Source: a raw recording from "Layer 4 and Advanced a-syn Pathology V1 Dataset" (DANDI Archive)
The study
Alpha-synuclein preformed fibrils, which seed Lewy-like aggregates, were injected into mouse primary visual cortex (V1), and neuronal calcium was imaged there in vivo: in layer 4 at 3-6 months after injection, and in another mouse line at an advanced stage.

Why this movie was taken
It is one of many runs made to follow activity over months, not chosen for its content. Live Scnn1a-Cre:GCaMP8s mouse 1271, 5 months after injection; the file does not say whether it got fibrils or was a control. Two-photon imaging of GCaMP8s, a calcium indicator mainly in layer 4 excitatory neurons, brighter when they fire; it does not label aggregates. The run is labelled DG, read as drifting gratings; stimulus times are not stored. Left: fluorescence, fixed contrast. Right: dF/F in the same field against each pixel's 30th percentile in this clip, black 0% to white +70%, extra smoothing, dim pixels damped; fine speckle is noise, embossed edges are motion. Raw frames 736-1335 of 1500 at 10 Hz, 4 averaged per frame: 150 frames, 0.4 s apart, 0-59.6 s of clip time. Rigidly aligned (largest shift 7 px); bleaching not corrected. Scale not recorded; view may be rotated or mirrored.

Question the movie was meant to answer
Which labelled V1 neurons, if any, change in calcium during the visual stimulation run, when, and how are any changes distributed over cells and time?

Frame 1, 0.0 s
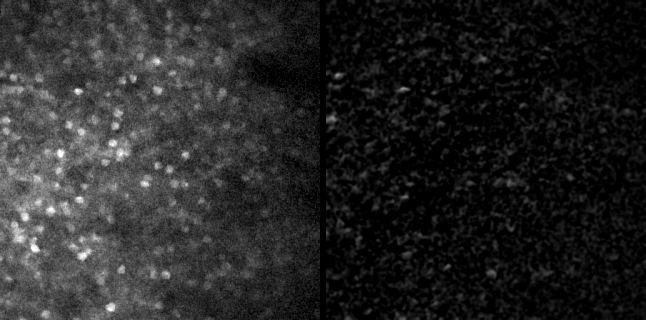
Layer 4 excitatory neurons of mouse V1, the main cortical recipients of visual thalamic input, are at or near their baseline calcium as the clip opens. In this circuit, thalamic and recurrent glutamatergic synapses depolarise each cell; when it spikes, voltage-gated channels admit calcium, GCaMP8s binds it and brightens, and buffering and extrusion then bring the signal back down over a fraction of a second to seconds. Other work shows that drifting gratings drive subsets of these neurons according to orientation, direction and receptive-field position, while inhibition and behavioural state set the gain. The run probes which cells respond here, although without stimulus times a transient cannot be tied to a particular grating.

Many compact somata stand out from a haze of labelled neuropil and out-of-focus cells. Their steady brightness reflects indicator expression, focus and resting calcium together, so the brightest cells are not necessarily firing. The dF/F map supports a quiet state: it is mostly noise, with a few weak patches, some elongated and perhaps from residual motion, and no coordinated rise across the population. Labelling fades toward one flank, where a dark zone is probably a blood vessel or its shadow. Nothing here reveals aggregates or whether this mouse received fibrils.

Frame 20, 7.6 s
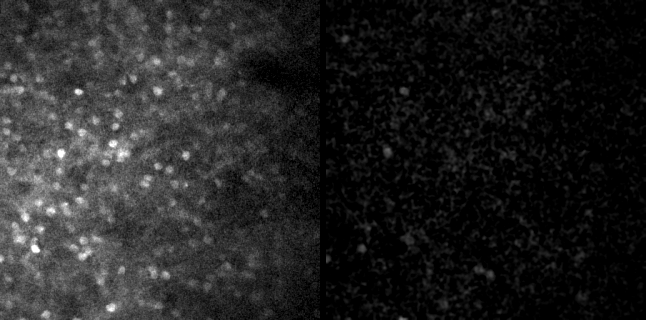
A handful of layer 4 neurons fire one after another while most of their neighbours stay near baseline, so activity here is sparse and staggered rather than a population-wide event. One soma in the densely labelled flank is the strongest signal at 0.4-0.8 s, then fades. A cell near it rises at 1.6 s, peaks at 2.4 s, stays strongly raised through 5.2 s, and is nearly back down at 7.6 s. Two others are highest at 5.2 s, when that long-lasting cell is still active. One of a neighbouring pair farther off then peaks at 6.4 s, and both are dim by 7.6 s.

These signals fill compact cell bodies that keep their positions, which favours spiking-related calcium entry over motion. GCaMP8s usually decays within about a second after brief firing, so the long-lasting cell's several-second elevation probably reflects repeated spikes. Differing stimulus preferences could explain the staggering, but spontaneous or state-related firing fits equally well. Active cells lie among silent ones, as expected in mouse V1, which lacks orientation columns.

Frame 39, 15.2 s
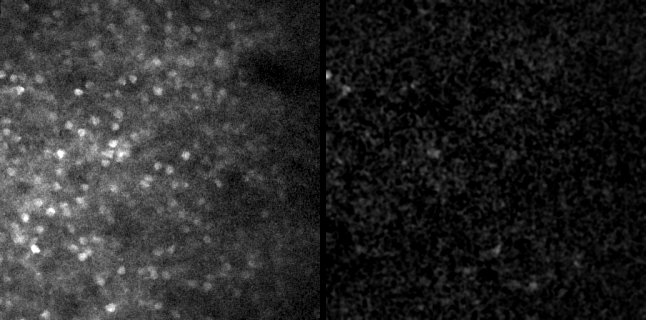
Firing stays sparse and passes among layer 4 neurons, mostly at the edge of the densely labelled flank, with no synchronous recruitment of the population. One edge soma, already modestly raised, peaks at 8.4 s and is nearly back to baseline by 10.0 s, when a nearby cell is raised instead; that one has faded by 11.2 s. Another edge cell, farther along the same flank, fires twice. It jumps at 10.4 s and subsides over about 2-3 s, then jumps again within 0.4 s at 14.0 s to become the strongest signal, while a few weaker somata rise in a distant group. By 15.2 s it is falling and a close neighbour is modestly up. The fall to near baseline between its two jumps makes two separate spike bursts likely, each followed by calcium clearance, although both edge cells lie partly outside the field and their amplitudes are uncertain.

The diffuse background dips across the field at 8.8 s and lifts at 14.0 s. Shared neuropil input could contribute, but the lift also reaches weakly labelled tissue, so a small focus or light-level change is at least as likely. Without stimulus times, neither pattern can be assigned to gratings.

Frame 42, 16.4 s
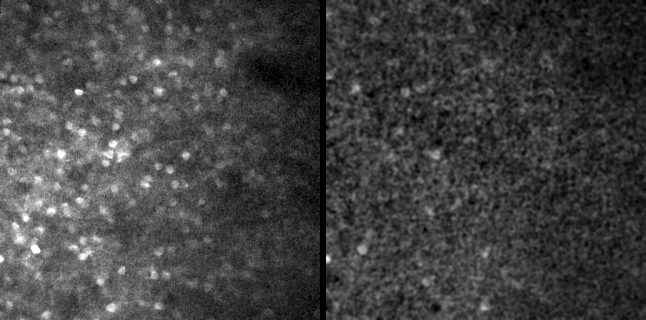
One layer 4 neuron in the densely labelled flank has probably begun firing again while most of its neighbours show no distinct rise. It is the cell that stayed active from about 1.6 to 5.2 s, so the same neuron is re-engaged after roughly ten seconds near baseline. Its soma is only weakly raised at 15.2 s, stands out at 15.6 s although the surrounding signal dips, and strengthens slowly through 16.4 s. A local rise against a falling background favours spike-driven calcium entry, and growth over about a second suggests repeated spikes adding calcium faster than it is cleared. The earlier edge cell meanwhile returns towards baseline, and the other border soma, last active near 8.4 s, is raised again by 16.0 s.

The field-wide lift at 16.0 and 16.4 s is weaker evidence of activity. Sparsely and densely labelled tissue brighten by similar fractions and the vessel-like zone brightens too, without sideways displacement or a clear change in the pattern of somata. That favours a light-level change, perhaps alongside diffuse neuropil signal, over brain motion. The faint patches elsewhere at 16.4 s, including one in the central cell cluster, therefore remain uncertain as firing.

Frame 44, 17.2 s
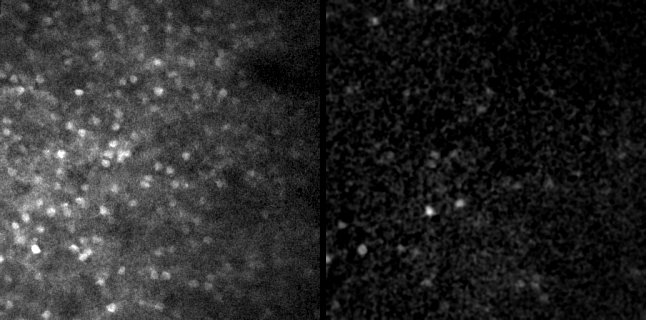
Two nearby layer 4 neurons between the central cell cluster and the densely labelled flank have probably fired within the same 0.4 s step. Both are only faint at 16.4 s, rise clearly by 16.8 s and remain the strongest signals at 17.2 s, with the one farther from the flank the weaker of the two. Shared thalamic or recurrent drive could recruit such a pair, but one coincidence cannot show it. The flank neuron that began near 15.6 s is still climbing, so its calcium entry probably continues, as with repeated spikes. Most other labelled neurons show no comparable rise.

The surrounding signal collapses by 17.2 s, even in sparsely labelled tissue, which favours the earlier lift being mostly a light-level change rather than neuropil activity. Both somata of the pair keep their local contrast as the background falls, which supports firing, while the central cluster's weak patches remain unconvincing.

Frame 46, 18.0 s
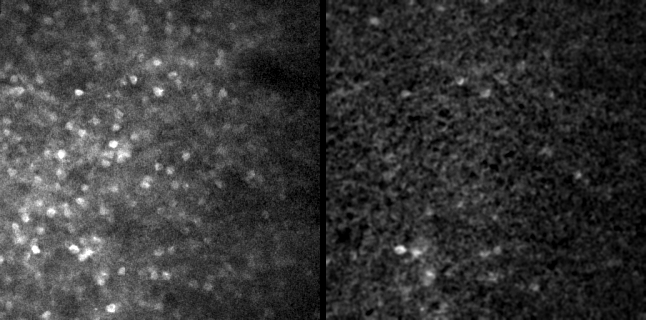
Activity passes to a new local group of layer 4 neurons as the earlier cells return towards baseline. The pair that rose near 16.8 s is already falling at 17.6 s and barely distinct by 18.0 s, and the flank neuron active since about 15.6 s fades with them. This sub-second decline fits calcium extrusion and indicator unbinding once spiking stops, although axial motion may steepen it.

Within the densely labelled flank, two somata strengthen by 17.6 s, while a close neighbour of one, barely visible until then, becomes the strongest signal at 18.0 s. Their staggered onsets and compact shapes favour separate spike bursts, probably under partly shared input. Diffuse signal around two of them could be active neuropil or out-of-focus cells.

At 18.0 s the background lifts again, even in sparsely labelled tissue, and distant somata sharpen, so the weaker rises elsewhere remain doubtful. The local group exceeds that lift.

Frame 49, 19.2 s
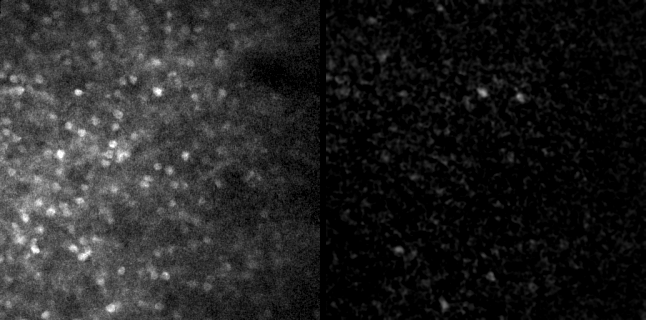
The local burst of layer 4 firing spreads to a few scattered neurons, then largely ends within about a second. In the densely labelled flank, the cell that led at 18.0 s stays strong at 18.4 s beside its neighbour, while the diffuse patch near them fades. Two further somata, one on either side of this pair, stand out at 18.4 s and remain raised at 18.8 s. By 19.2 s the leading cell is only weakly raised and the others are faint or lost, consistent with calcium clearance after brief spiking.

Farther away, two somata towards the dark vessel-like zone are clearest at 18.8 s, one having been weakly raised before. Both outlast most of the flank group, although the background is falling, which favours real firing with a later onset. Their overlap could reflect shared input or chance.

Dark rims beside the outermost flank cell at 18.4 s suggest displacement, and the field-wide drop by 19.2 s suggests a focus or light-level change, so amplitudes and apparent decay rates are uncertain.

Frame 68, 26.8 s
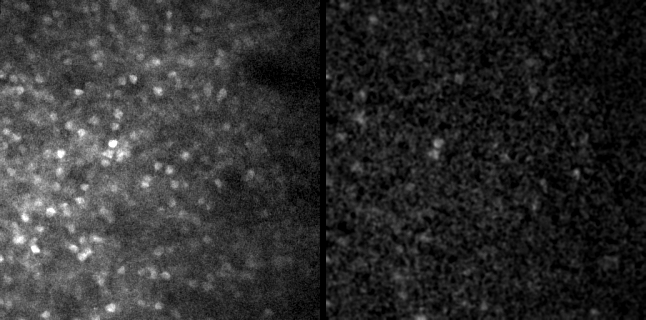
Layer 4 firing stays sparse: one neuron is active alone, then a brief multi-cell episode follows, before activity reaches the central cluster. As the pair near the vessel-like zone falls back to baseline, a soma beside it becomes active at 20.4 s, is strongest by 20.8 s, holds until about 22.0 s and is nearly quiet by 23.2 s. At 24.0-24.4 s several separate neurons are raised, most strongly one at the edge of the densely labelled flank. That cell stays high through 25.2 s while most companions weaken, probably because it fires longer. An isolated soma in the sparsely labelled tissue joins later, peaking at 25.2 s, so the episode has at least two phases. Shared input could explain the common onset. The low background at 24.4 and 25.2 s favours spiking over a field-wide artefact.

One participant at 24.4 s had also led the flank burst near 18.4 s, so individual cells can be re-engaged, whether by a repeated stimulus or spontaneously.

By 26.8 s two adjacent central-cluster somata stand out, the larger visibly brighter in raw fluorescence. This is firmer evidence of firing than that cluster's earlier weak patches, although the field-wide lift probably inflates it.

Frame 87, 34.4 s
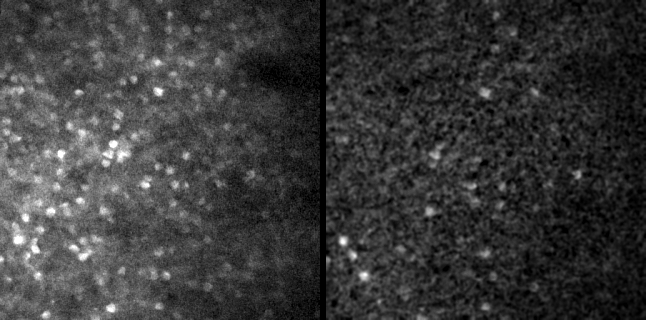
Layer 4 firing falls almost silent, then rebuilds through small bursts into a broader episode. The central pair is back to baseline by 28.0 s, although a field-wide drop exaggerates that quiet. At 28.4 s the flank-edge neuron that led the 24 s episode fires again, together with a soma beyond the central cluster, and both fade within about a second. From 30.0 s a third cell, in the densely labelled flank, becomes steadily raised. The soma beyond the cluster returns near 31.6 s.

At 32.8 s several cells step up together: the steadily raised flank neuron about doubles its signal, the flank-edge neuron returns, and a soma between flank and central cluster goes from near baseline to clearly active. The flank neuron's slow phase followed by this abrupt rise suggests low-rate spiking giving way to a burst, and the common onset suggests shared visual or recurrent drive, though it could be chance. The rises persist at 33.2 s against a low background, which favours real calcium entry.

The leading flank cell stays high at 34.4 s, when two of its neighbours are also strong and the smaller central partner from 26.8 s is weakly re-engaged. The background lifts too, so weaker distant rises remain uncertain.

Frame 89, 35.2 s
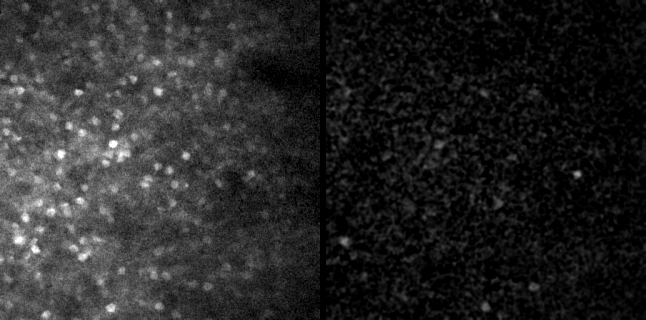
The broader layer 4 episode breaks up within about 0.8 s, leaving a few neurons with raised calcium. The three strong flank cells fall sharply by 34.8 s. By 35.2 s one is still weakly raised and the other two are almost at baseline, as is the soma between the flank and central cluster. Extrusion and indicator unbinding after spiking stops would explain this, but the background also collapses across the field, so a focus or light-level change probably exaggerates the speed.

An isolated neuron in the sparsely labelled region behaves differently. It is modestly raised at 34.4 s, peaks at 34.8 s and remains the strongest signal at 35.2 s, despite the falling background. That makes a later spike burst likely, and supports at least one of the distant rises being real. In the central cluster, emphasis moves from one soma to an adjacent one at 34.8 s before fading, but slight displacement of the tissue makes a true handover uncertain. Shared drive that recruits cells with different timing would fit, as would independent firing.

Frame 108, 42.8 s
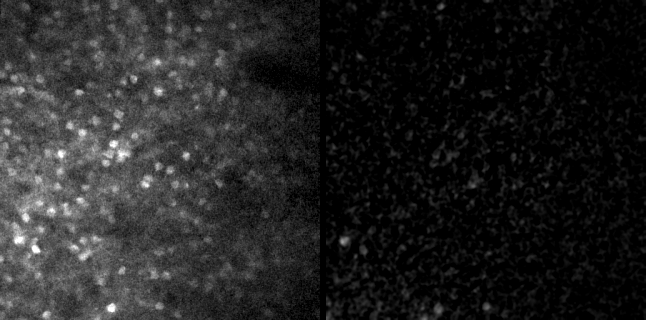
Layer 4 activity centres on one long-lasting response in the densely labelled flank, with briefer firing scattered around it. The long-lasting cell is the flank neuron that led the 32.8-34.4 s episode. Its signal dips near 36.0 s without reaching baseline, strengthens abruptly at 36.8 s, peaks at 38.8 s and is still raised at 42.8 s. GCaMP8s clears too quickly for one short burst to explain this, so repeated spiking probably maintains its calcium. A close neighbour is raised at 37.6 s and again at 41.6-42.0 s but shows no matching peak at 38.8 s, which argues against simple signal spill between them. Meanwhile the isolated sparse-tissue neuron fades by 37.6 s.

A flank-edge soma is strong from 36.8 to 37.6 s and weaker at 39.2 s. At 38.4 s a soma towards the vessel-like zone jumps from near baseline to one of the strongest signals, bright in raw fluorescence, and falls to about a third by 39.2 s, a clean brief burst followed by clearance. As it fades, a soma beyond the central cluster peaks at 39.2 s and is nearly baseline by 40.4 s. A second edge soma leads at 40.4 s and fades by 42.8 s. The elongated flank signal at 40.4 s may partly be displacement. Different inputs or spontaneous firing could explain these mixed durations.

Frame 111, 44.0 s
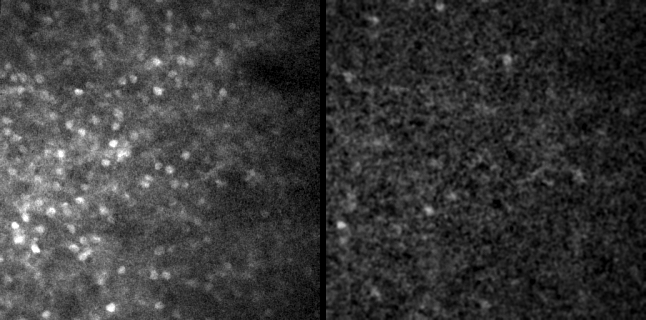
The persistent flank neuron nears baseline as other layer 4 cells take over, so activity is again handed between scattered cells. It is only weakly raised through 43.6 s, consistent with its sustained spiking ending. A close neighbour begins to rise by 43.6 s and is the strongest signal at 44.0 s, when its soma is also brighter in raw fluorescence. Growth over two steps favours a real burst.

A soma beside the vessel-like zone appears by 43.2 s, is clearest at 43.6 s despite a lower background, and persists at 44.0 s, so it has probably fired too. Between flank and central cluster, one soma is raised only at 43.6 s and another stands out at 44.0 s. These could be brief bursts, but each is seen clearly once.

At 44.0 s a thin, branched process appears in the sparsely labelled tissue. It may be a calcium-filled dendrite, but the field-wide lift makes it at least as likely that axial motion brought it into focus.

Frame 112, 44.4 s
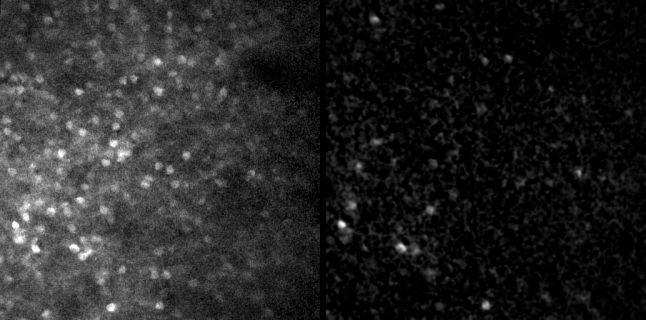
Layer 4 firing now recruits several more neurons while the cell that led at 44.0 s stays strongly active, so a scattered group overlaps in time. In the densely labelled flank, that leader remains bright, which suggests continued spiking. Farther along the flank, one soma jumps from near baseline to strong within 0.4 s, visibly brightening in raw fluorescence, and the cell touching it rises more weakly. The weaker signal could be co-firing or partial spill from its neighbour. A more distant soma, barely raised before, also becomes distinct. These gains occur as the background collapses across the field, which favours spike-driven calcium entry, possibly under shared drive.

The soma between flank and central cluster persists, slightly weaker, so its burst is now seen in two steps. The cell beside the vessel-like zone also stays raised, joined by a weaker neighbour.

The branched process disappears with the background, strengthening the case for axial motion, although a compact soma near it remains weakly raised.

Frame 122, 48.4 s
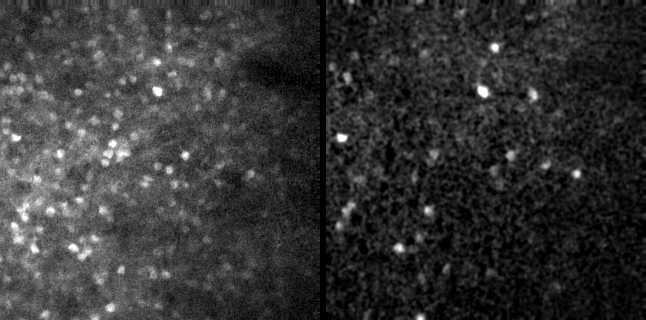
Layer 4 firing lapses, then rebuilds with several of the same neurons as the tissue itself starts to move. Most of the group active at 44.4 s is quiet by 45.2 s, with its leader fading, and a soma beyond the central cluster is raised at 45.6 s. At 47.2 s the flank neuron that had jumped at 44.4 s and the soma between flank and central cluster rise in the same step, while the isolated soma in sparse tissue builds up. Their joint return suggests shared drive, perhaps a repeated stimulus, but two overlaps could be chance.

By 48.4 s two widely separated somata, one towards the vessel-like zone and one at the flank's edge, have gone from near baseline to the strongest signals in two steps, both bright in raw fluorescence, so spike bursts are likely. These are the cells that fired at 38.4 s and at 24 and 28.4 s, so they too are re-engaged. A third soma towards that zone had built up since 47.2 s.

From 47.6 s the tissue slides sideways, by almost half a soma's width at 48.4 s, after staying nearly still until then. A body movement is the likely cause, so behavioural state may be changing as cells are recruited. Motion and the field-wide lift may inflate weak rises, but not these three.

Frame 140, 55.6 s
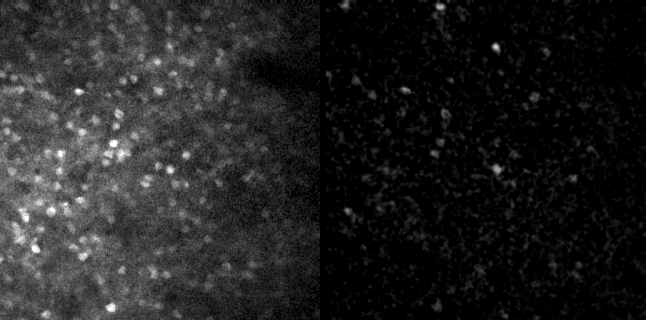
Layer 4 firing broadens into the widest episode so far, then breaks up over several seconds as individual cells drop out at different times. About 20 of some 290 labelled somata are clearly raised together at 50.0-52.0 s, against two or three on average before 44 s. The two leaders from 48.4 s remain strong at 49.6 s. The one towards the vessel-like zone then declines through 53.2 s, while the flank-edge cell fades more unevenly. Meanwhile a central-cluster soma builds to a peak around 50.8 s as several neighbours join. These staggered peaks favour separate spike bursts under partly shared drive. At 53.2 s another soma beyond the cluster becomes the strongest signal and remains raised at 55.6 s. The central cell and one towards the vessel-like zone rebound at 54.4 s, consistent with renewed spiking.

The tissue is displaced most, by nearly a soma's width, at 50.0-50.4 s, and has largely settled by 51.2 s, while recruitment continues. At 55.6 s most cells are near baseline although the tissue is still slightly displaced, so displacement alone does not create these signals. In awake mice viewing gratings, running on average enlarges calcium transients in V1 excitatory neurons, with no significant difference in layer 4 (PMC5030095). A movement-linked rise in gain is therefore plausible here, but behaviour was not recorded with the clip.

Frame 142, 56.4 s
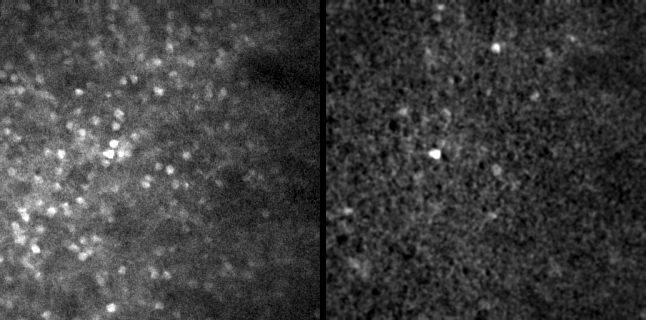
A single central-cluster neuron fires strongly again as the remaining layer 4 activity runs down, so firing is concentrated in very few cells. It is the soma that peaked near 50.8 s and rebounded at 54.4 s. It is only weakly raised at 55.6 s and fainter at 56.0 s, then becomes by far the strongest signal at 56.4 s and is plainly brighter in raw fluorescence. Such a jump within 0.4 s fits a high-rate spike burst adding calcium much faster than it is cleared. The bright soma touching it shows no comparable rise, which argues against a focus change across the cluster and shows that close neighbours need not be recruited together.

The neuron towards the vessel-like zone stays raised throughout, probably through continued spiking, while the soma beyond the cluster fades, consistent with calcium clearance.

At 56.4 s the field-wide background lifts and a few somata turn darker than baseline, so a light-level change and perhaps slight axial motion accompany the burst, although the tissue does not shift sideways at this step. Weak patches elsewhere are not convincing firing.

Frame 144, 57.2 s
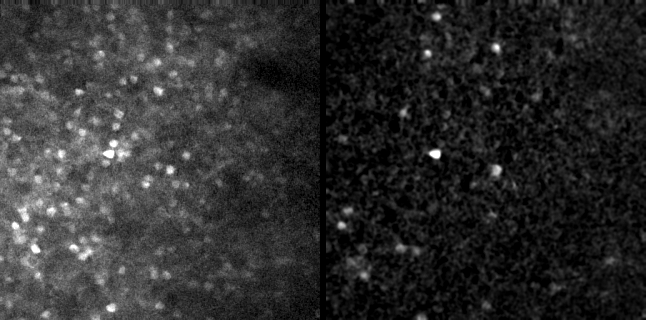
Layer 4 firing broadens again around the central-cluster neuron, which keeps its calcium high instead of clearing it. Its soma dips slightly at 56.8 s and is at least as strong again by 57.2 s, so repeated spiking probably sustains the response; its touching bright neighbour still shows no comparable rise.

Other cells join at different rates. A soma beyond the cluster climbs at both steps, suggesting renewed firing after its fade. In the densely labelled flank, one soma is faintly raised at 56.8 s and strong by 57.2 s, while a close neighbour peaks earlier and a nearby pair rises weakly. On the vessel-like zone's side of the cluster, the persistent neuron stays active, another soma builds up, and a third appears only at 57.2 s.

These rises occur while the field-wide background falls, favouring spike-driven calcium entry. Shared visual or recurrent drive could recruit this scattered group, but residual axial motion may still alter individual amplitudes.

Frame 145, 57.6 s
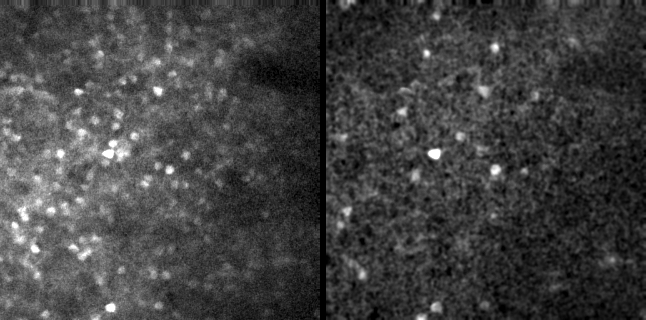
The central-cluster neuron keeps firing as its companions begin to diverge, so the broad layer 4 episode is being sustained by a changing set of cells. Its soma remains by far the strongest signal, and the one beyond the cluster strengthens slightly, consistent with continued spiking in both. In the densely labelled flank, the soma that had surged at 57.2 s already weakens and the nearby pair is lost. On the vessel-like zone's side, the soma farthest from the cluster also fades, while two others there stay raised. These losses run against a field-wide background lift, so calcium clearance after short bursts is likely, although slight axial motion could contribute.

A soma just beside the central cluster stands out again, brighter in raw fluorescence too, and another towards the vessel-like zone strengthens. Both were active in the 48-54 s episode, so the same cells are probably being re-engaged, though the lift inflates them. Arc-shaped and dark-edged signals near neighbouring somata suggest tissue displacement, and the tissue has begun to slide sideways again, so the other weak gains are not secure evidence of firing.

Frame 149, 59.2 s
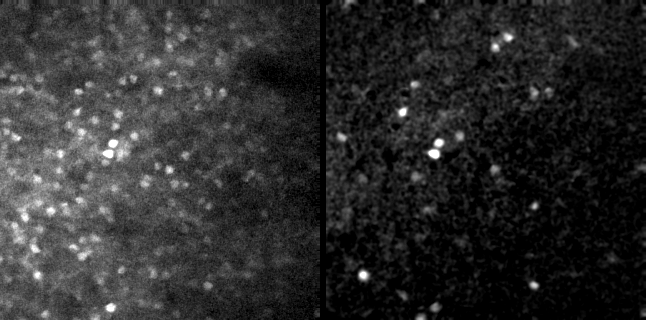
The central-cluster neuron keeps firing and its touching neighbour, quiet so far in this episode, joins it, so these adjacent layer 4 cells can be recruited together but with different onsets. The neighbour rises by 58.0 s, matches the first cell by 58.4 s and stays strong at 59.2 s. Both remain bright as the background collapses, which favours spiking in each over signal spill or a focus change. The pair had risen together weakly at 26.8 s, yet the neighbour stayed silent during the first cell's strong firing near 50.8 s, so their coupling is not fixed.

Elsewhere activity turns over while recruitment is again wide, with over 20 somata raised at 58.0-58.4 s. The soma beyond the cluster stays high until 58.4 s, then weakens, consistent with calcium clearance. In sparse tissue, two well-separated somata build to peaks around 58.4-58.8 s and then decline. A flank soma that had faded rebounds at 58.8 s and is strong by 59.2 s, as is a cell between flank and central cluster that was also active near 51 s. Towards the vessel-like zone, a new soma appears beside the persistently active one at 59.2 s.

This second wide recruitment again comes with sideways displacement, largest at 58.4 s, so a movement-related gain change is plausible. Displacement makes weak rises unreliable, and no stimulus link can be established.

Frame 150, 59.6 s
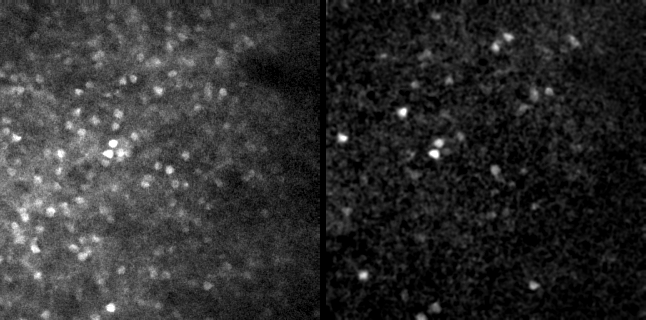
Layer 4 firing begins to thin out in places as the clip ends, with a few neurons holding their calcium high while others clear it. Both touching central-cluster cells stay raised, but one weakens more than the other and the soma beside them fades. This suggests separately timed spiking even in neighbours recruited together. One sparse-tissue soma falls sharply within 0.4 s, and the close pair towards the vessel-like zone weakens, consistent with calcium extrusion after firing slows. A soma at the densely labelled edge, one of the 48.4 s leaders, strengthens against this trend and probably fires again. Small gains nearer the vessel-like zone are too close to noise to count.

Across the clip, activity has been sparse, with many cells re-engaged. Until about 47 s only a few cells were active at most moments; two wide episodes then recruited up to about 8% of labelled somata at once, both as the tissue was displaced. Even these left most cells silent and had staggered onsets, so there was no whole-population event. Visual, recurrent or movement-related drive remains plausible, but without stimulus or behaviour records neither grating responses nor any effect of alpha-synuclein can be judged.

